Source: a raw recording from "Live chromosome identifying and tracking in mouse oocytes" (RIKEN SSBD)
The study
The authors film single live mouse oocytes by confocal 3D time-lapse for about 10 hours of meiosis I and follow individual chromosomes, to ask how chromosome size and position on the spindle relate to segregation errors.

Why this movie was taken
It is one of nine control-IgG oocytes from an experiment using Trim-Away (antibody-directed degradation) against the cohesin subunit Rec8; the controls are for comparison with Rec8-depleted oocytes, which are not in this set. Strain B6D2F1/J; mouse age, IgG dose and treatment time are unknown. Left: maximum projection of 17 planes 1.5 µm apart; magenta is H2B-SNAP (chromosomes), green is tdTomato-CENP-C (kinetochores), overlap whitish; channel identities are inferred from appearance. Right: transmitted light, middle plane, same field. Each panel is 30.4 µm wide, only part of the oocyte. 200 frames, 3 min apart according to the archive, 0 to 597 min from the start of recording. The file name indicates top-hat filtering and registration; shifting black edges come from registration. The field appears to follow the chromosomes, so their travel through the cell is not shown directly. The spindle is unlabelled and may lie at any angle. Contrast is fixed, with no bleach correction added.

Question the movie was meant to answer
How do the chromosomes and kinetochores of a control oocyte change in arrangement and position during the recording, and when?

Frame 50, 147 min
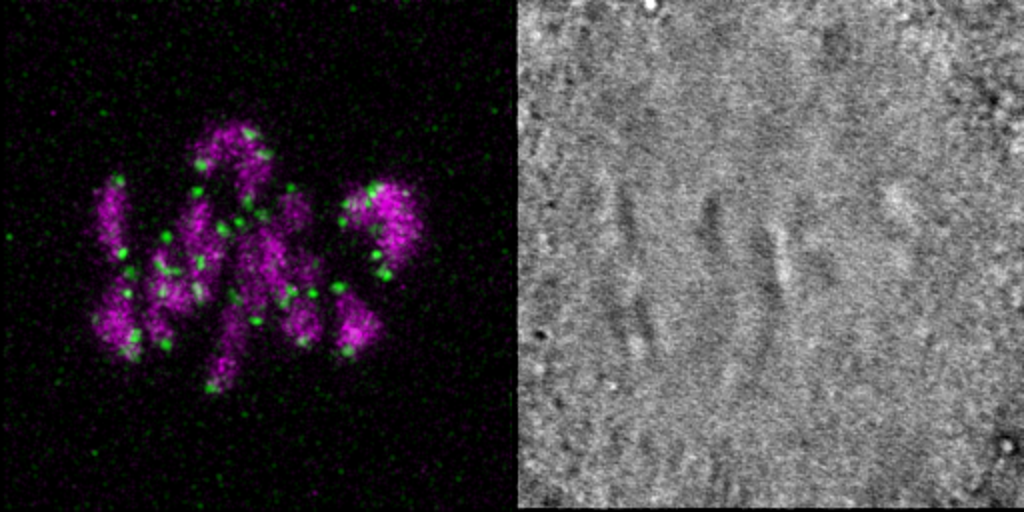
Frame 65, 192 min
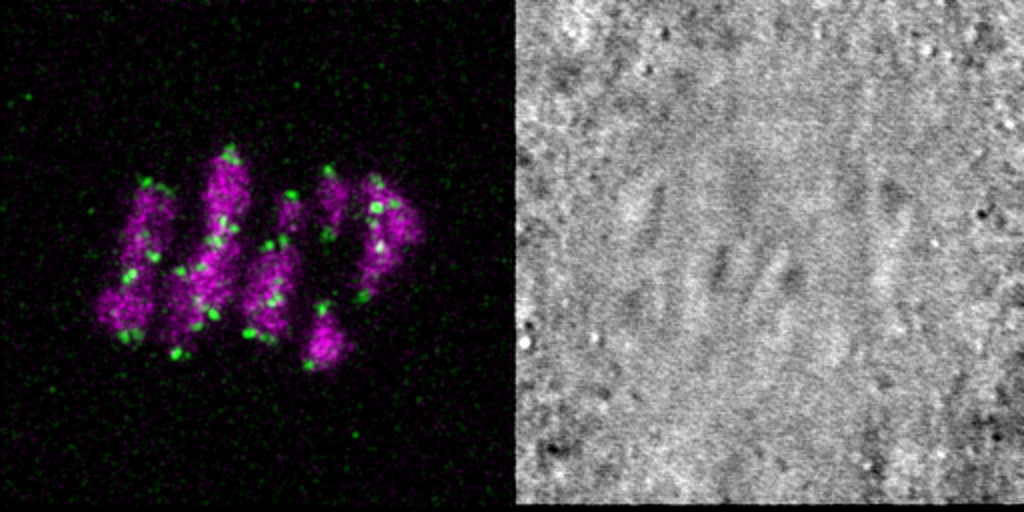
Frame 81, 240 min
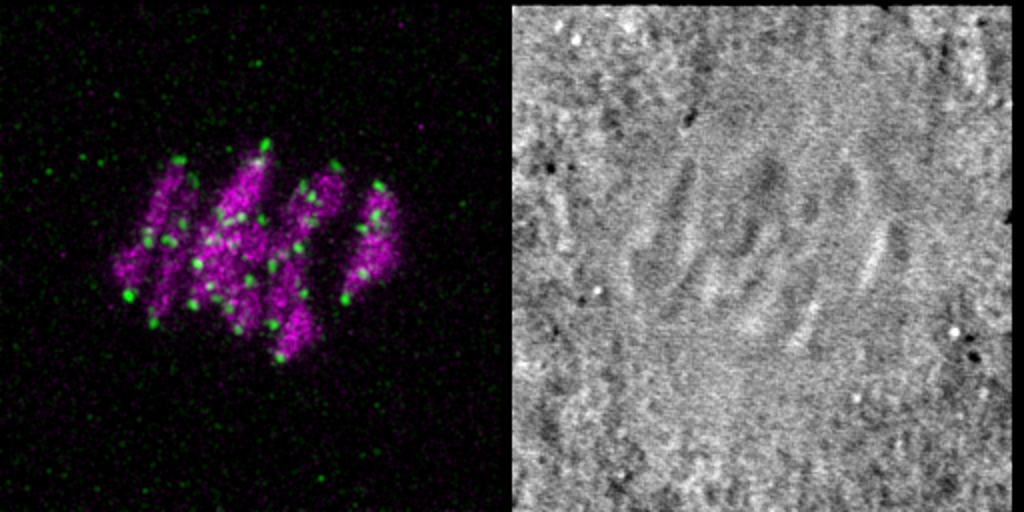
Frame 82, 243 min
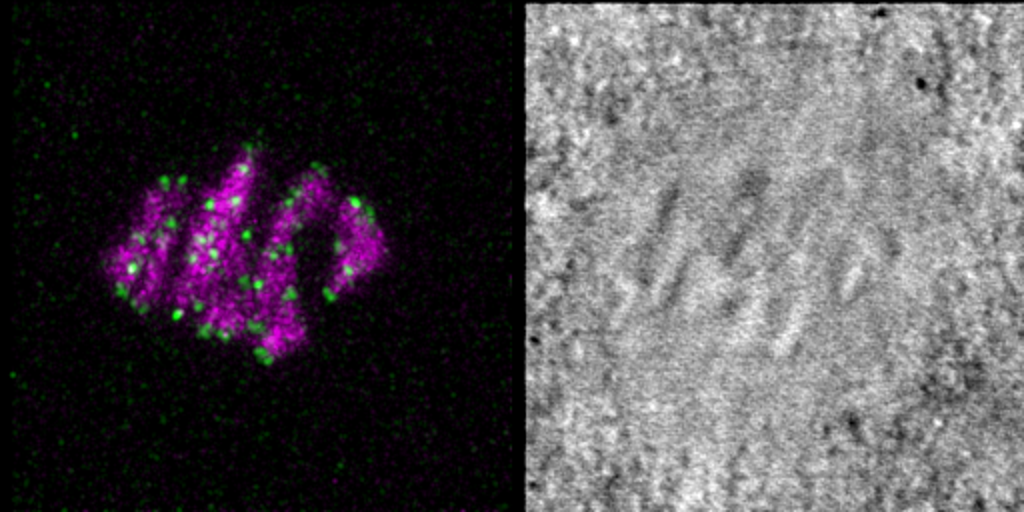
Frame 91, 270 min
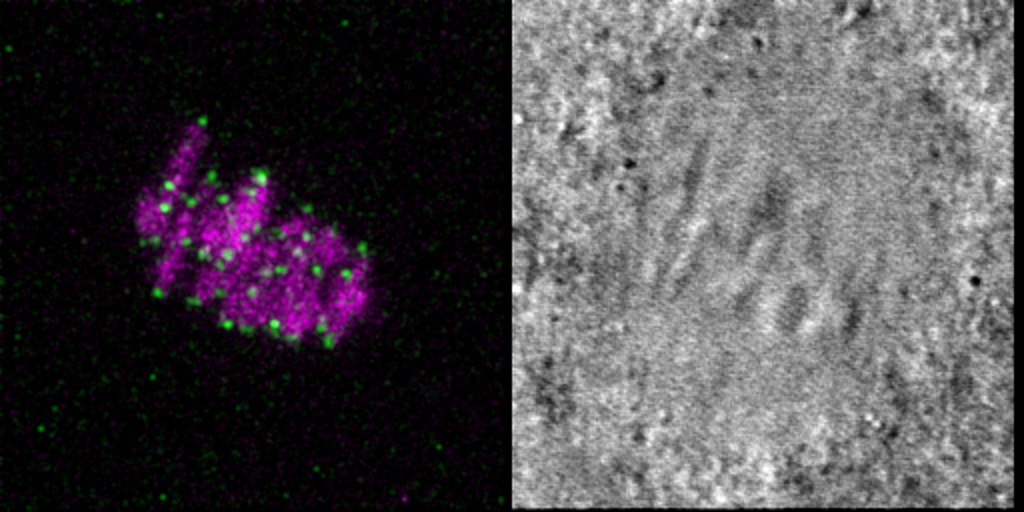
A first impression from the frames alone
The stray bivalent may be traceable back to about 135 min, so it may be a bivalent that never congressed rather than one that left a formed plate. Seen: the notes follow the stray from about 282 min. In the sheets, a similar compact, wedge-shaped, H2B-bright body with a CENP-C focus at its outer tip already sits at the same margin, toward the same end of the set, at 135, 147, 153, 168, 186-204, 219, 237-243 and 288 min, before the stray of 324-339, 357, 375-426, 453 and 510-528 min. Inference: one bivalent may have kept an off-centre position for about 6 h because of its shape, size or first attachment. This bears directly on the study's question of how chromosome size and position relate to errors. Limits: at 204-219 min two such bodies lie side by side, and at 255-270 and 306 min the body merges with its neighbours, so identity is unproven.

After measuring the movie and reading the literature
Stray chromosome pair: early origin possible, unproven
In one control mouse egg cell, a chromosome pair that sits apart from the others from about 5 hours looks like a body already at the same edge before 4 hours, but it is lost in the crowd for about 40 minutes between, and the flattened view cannot show whether the early body was truly off-centre.

What could not be tested comes first. Whether the stray bivalent of 324-528 min is the margin body of 105-243 min, and whether that early body was truly off the equator, needs the 3D stack; only a projection is available. One further test, kinetochore linking through the crowded interval, was run and failed.

What is seen. In this one oocyte a compact, H2B-bright wedge with an outer kinetochore signal lies at the same margin at the listed times, and is followable at 105-243 and 282-528 min.

Identity. Between 246 and 282 min it is packed among neighbours. Backward tracking joins the two stretches in 20 of 24 settings, and other bodies traced backward land on it in 19 of 608; forward tracking joins them in 4 of 24. Forward tracking also slips where the body is plainly visible (10 to 22 of 24), so it is weak evidence. Kinetochore linking is better evidence against: 7 to 9 of 9 on visible stretches before the gap, but 0 of 27, 2 of 9 and 1 of 9 within it. H2B content and shape agree before and after. Transmitted-light contrast changes near 306 min, a second doubtful point. I put identity at about 60%.

Congression. The tracked position never crosses the line of the other chromatin in 142 frames, 105-528 min. But at 246-279 min it is flush with the margin (median 3.2, minimum 1.7 um), and at 105-132, 168-183 and 324-405 min about 12% of other chromatin lies farther out on its side. It stands out at 135-165 and 186-243 min, when a similar small share lies equally far out on the opposite side. That could be a loose or oblique belt: a ring-like gap and a transmitted-light gradient suggest tilt (inferred). Projection could therefore have produced the early offset and could hide an exchange. Approach to the plate edge and renewed departure is at least as plausible as never congressing.

Other oocytes. None of three opened movies repeats it or can settle it. In L10 an outlying bivalent at about 213-240 min rejoins by 243 min; a late outlier there has no established early history.

Cause, attachment and effect on division are untested. The likely source paper was not readable. The nearest opened paper, PMC12457643, describes belt-to-plate alignment in populations. What may be new is one stray's possible history.

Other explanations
1. Different bivalents before and after (about 40%). For: the failed links above, a second compact body beside W at 201-228 min that merges, contrast change near 306 min. Against: backward tracking, similar H2B sum and wedge.
2. The early offset is partly projection of an oblique belt (about 50%, compatible with either identity). For: ring-like gap at about 186-261 min; lower parts bright and upper parts dark in transmitted light, uncalibrated. Against: in-plane texture (coherence about 0.3), 4 um spot spacing.
3. Same bivalent, reached the plate edge at about 246-279 min, then slid out again (about 35%). For: offset minimum there. Against: 0 of 142 frames cross the line.
4. Bleaching, display scaling or spliced frames (under 3%): slow fading, continuous motion, consecutive sightings.

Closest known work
Nearest opened: PMC12457643 (passages), same laboratory: prometaphase belt, then stretching and alignment; in controls all pairs stretched at the equator by metaphase; merotelic attachments favour the outer region. Same: mouse oocyte MI, position on the spindle. Differs: population data, no passage seen tracing one stray backward. Left as new: only a possible single-oocyte history of one stray.
PMC4507009 (passages): 3D kinetochore tracking in aged oocytes, distance from the equator plotted. Same: the method that would settle this. Differs: bivalents that separate into univalents.
PMC3220673 (passages): checkpoint signal from one bivalent; asynchrony of congression and spindle formation. No tracking of a stray.
PMC3898714 (abstract opening only; not opened): says the first division is unaffected by rare misaligned bivalents.

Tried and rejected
Wrong seed coordinates, discarded; library failure. Single fixed-scale forward tracking slipped to neighbours, replaced by 24 settings, then checked on visible stretches: forward tracking is weak there too, so its failure in the gap is no longer weighed as strongly. Kinetochore linking, unvalidated before, works on visible stretches before the gap and fails in it; it is unreliable after it. The contrast change, first placed across the gap, falls mainly at about 306 min. Tracked positions after about 530 min rejected. H2B share is inflated by overlap, so isolated bodies were compared. Transmitted-light depth is uncalibrated and did not decide projection against true offset.

